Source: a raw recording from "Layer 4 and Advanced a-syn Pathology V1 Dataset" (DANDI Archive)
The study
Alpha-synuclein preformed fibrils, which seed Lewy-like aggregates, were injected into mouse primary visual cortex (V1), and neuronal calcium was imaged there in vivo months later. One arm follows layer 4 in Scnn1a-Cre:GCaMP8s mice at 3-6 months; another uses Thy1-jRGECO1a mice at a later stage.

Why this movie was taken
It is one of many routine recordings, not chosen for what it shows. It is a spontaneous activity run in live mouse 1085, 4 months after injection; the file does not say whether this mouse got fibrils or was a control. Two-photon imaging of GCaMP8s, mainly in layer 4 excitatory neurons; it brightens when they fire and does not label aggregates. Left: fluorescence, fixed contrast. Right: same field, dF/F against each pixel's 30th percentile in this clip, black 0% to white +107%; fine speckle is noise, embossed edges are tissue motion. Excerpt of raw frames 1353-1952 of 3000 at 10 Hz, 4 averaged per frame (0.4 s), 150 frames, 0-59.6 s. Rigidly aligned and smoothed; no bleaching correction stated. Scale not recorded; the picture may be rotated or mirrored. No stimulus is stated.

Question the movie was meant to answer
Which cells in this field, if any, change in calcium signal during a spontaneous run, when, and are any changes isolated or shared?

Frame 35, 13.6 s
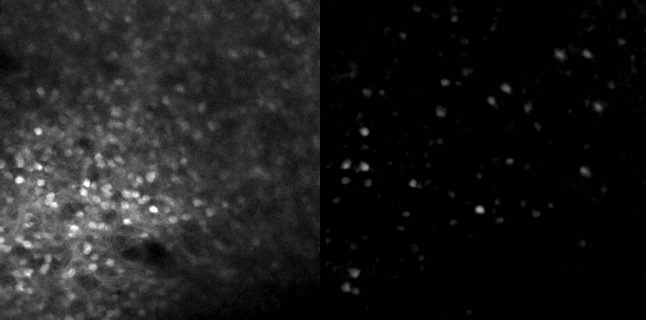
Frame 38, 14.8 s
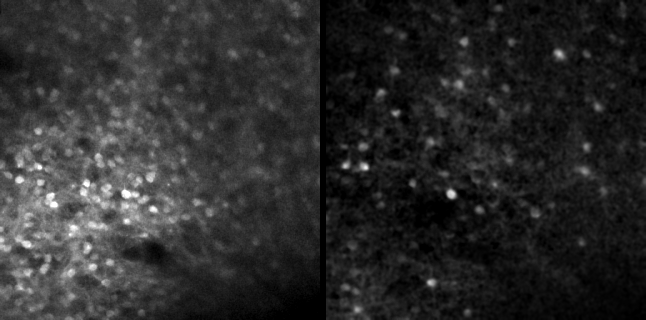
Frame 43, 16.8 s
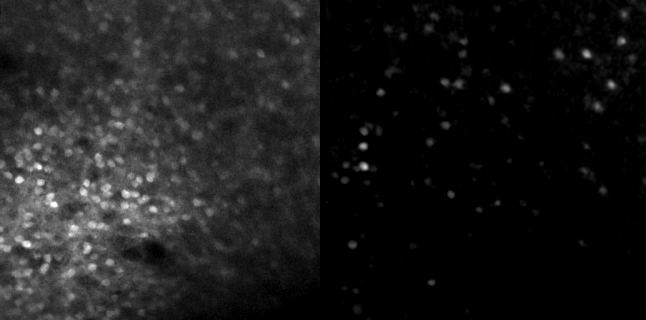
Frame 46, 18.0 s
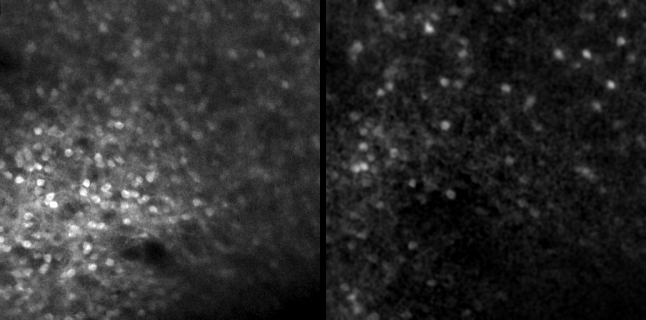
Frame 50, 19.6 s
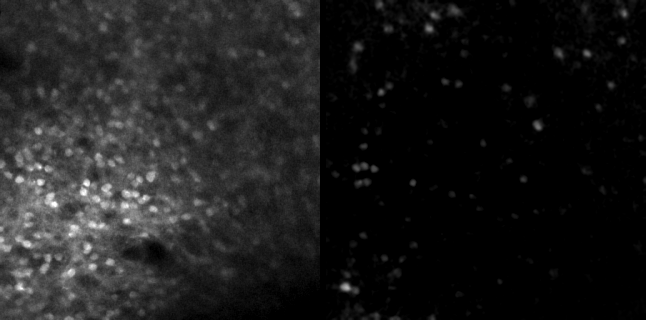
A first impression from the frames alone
Abrupt background drops recur, and the evidence for a neural cause is weaker than the notes imply. Seen: diffuse signal falls by 12-20% within about 0.4-0.8 s near 13.6, 16.8, 19.6, 27.2, 34.4, 38.8, 45.2 and 54 s, and active somata survive. The notes favour a pause in neuropil activity because resting somata lose proportionally less. Inference: an additive change, such as stray light or diffuse out-of-focus fluorescence, would do the same, because equal subtraction is a larger fraction of dimmer tissue. Only a purely multiplicative change, such as laser power, predicts equal fractions. Regional recovery at 18.0 and 39.2 s still supports some neural part. If neural, these are field-wide pauses in shared drive every few seconds.

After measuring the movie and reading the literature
Background dips: mostly neural, not just laser flicker
The background glow in this mouse's visual cortex really does dip by about 10-25%, often within half a second, and the dips look mostly like the low side of ordinary shared brain activity rather than stray light or laser flicker alone, though the cause was inferred from the images and never measured directly.

No record of laser power, dark level, behaviour or electrical activity comes with this movie, so what causes the dips is inferred, not measured. One check also failed: in one of six movies (other3) cell activity does not follow the background.

The dips are real. At 7 of the 8 listed times the glow between cell bodies is in the lowest 13% of frames, down to 0.78 of its median. The eighth, 34.4 s, is mostly a return from a peak.

The first reader proposed plotting absolute loss against brightness. Stray light should remove the same amount everywhere; instead bright neuropil loses 2.8-4.6 times more than the vessel lumen in 8 of 8 windows. The constant additive reading is rejected. The black corner is clipped and cannot be a control.

Loss proportional to brightness also fits laser power. Under pure gain a resting soma's excess over its ring must change by the same fraction as the background. It changes by 0.24-0.39 of it, depending on which cells are chosen, and an injected gain was recovered. In 9 of 9 windows the excess fell less than the ring, and in 9 of 9 regional differences remained after fitting one gain and one offset. Gain-corrected somatic onsets are rarer at low background, even with background taken from the opposite half of the field: rho 0.12, p 0.015 here, positive in 5 of 6 movies. The effect is small.

I therefore favour shared neuropil calcium as the main cause, about 80%. A gain part of up to roughly a quarter to 0.4 here, and 0.6 in other4, is not excluded; single cells in other4 and other2 rarely separate the two. Some of the loss pattern repeats between dips. Blood flow and axial motion were not directly tested.

'Pauses' is too strong: 7 deep excursions match 6.7 in surrogates, and rises are as abrupt as falls.

Processing is an unlikely source. Contrast is fixed, rigid alignment and 0.5 px smoothing cannot dim a whole field, and the dips last one to six frames of the left panel. Averaging four raw frames hides timing under 0.4 s and may alias faster rhythms. The 30th-percentile baseline does make the right panel look falsely black at dips. Only 60 s of a 300 s run was seen.

The nearest opened paper, on V1 layer 2/3 neuropil (PMC5519560), already reports coherent neuropil fluctuation; little is new. The record does not mention the dips. With injection unknown, nothing can be said about alpha-synuclein.

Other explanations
Constant additive light or offset drift: rejected by loss against brightness, 8 of 8 windows. About 1%.
Diffuse out-of-focus fluorescence that follows labelling: fits, but is calcium from labelled processes and part of the neural reading.
Pure laser or detector gain: rejected as sole cause (slope 0.24-0.39, not 1). Gain plus one offset: rejected as sole cause, 9 of 9 windows with regional residuals, and loss slope across pixels (0.12-0.27) exceeds quiet-soma loss in 9 of 9. Gain as the larger part: about 8%; as a minor part: about 25%, compatible with the neural reading.
Motion: no change in lateral shift or template match. Sharpness correlates weakly with background (r = -0.33 on frame differences), slightly sharper when low, opposite to defocus. No z-stack, so axial motion is not fully excluded; about 5%. In other2 background correlates with shift (0.37, 0.51), so motion or arousal may enter there.
Blood absorption: expected slower than single-frame falls and rises (established knowledge; no vessel measurement); about 6% as main cause.
Distinct pauses: not supported, 7 dips against 6.7 in surrogates.
Fibril effect: untestable, injection unstated.

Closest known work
Nearest: PMC5519560 (opened, passages read). Mouse V1 layer 2/3, OGB and GCaMP6s: stimulus-independent neuropil changes are coherent to at least 200 um, fall gently with distance, and are stronger in light anaesthesia than quiet wake; it cites Kerr et al. 2005 for spontaneous neuropil tracking the ECoG. Same: field-wide shared neuropil fluctuation in V1. Differs: layer 2/3, gratings shown, no fibril study. Left as new: only that it is seen in Scnn1a GCaMP8s fields without a stated stimulus, in this dataset; no new principle.
PMC9950142 (opened, passages read): S1 layer 2/3 GCaMP6f under anaesthesia; neuropil follows LFP slow oscillations. Differs in area, layer, known state.
PMC5955878 (opened, passages read): stargazer V1; neuropil and most neurons fall during absence seizures. Differs: EEG-defined seizures.
PMC8643497 (opened, passages read): fibril-seeded mice, awake S1 layer 2/3; more activity and whisking-linked synchrony. Neuropil is corrected as contamination; no pauses in the passages read.

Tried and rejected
Black corner as unlabelled control: clipped to the display floor. Onset test without gain correction (rho 0.54): could be inflated by gain; replaced by rho 0.20, then by the opposite-half test, rho 0.12. Opposite halves were left and right only. Active-cell excess as proof of sparing: confounded by transient decay. Vessel loss fraction: depends on the dark level at net 24 units; absolute loss used. Periodic pausing: no dominant period.
Corrected from my first draft: 'five-fold' vessel contrast is 2.8-4.6-fold; probability lowered from 85 to 80%.

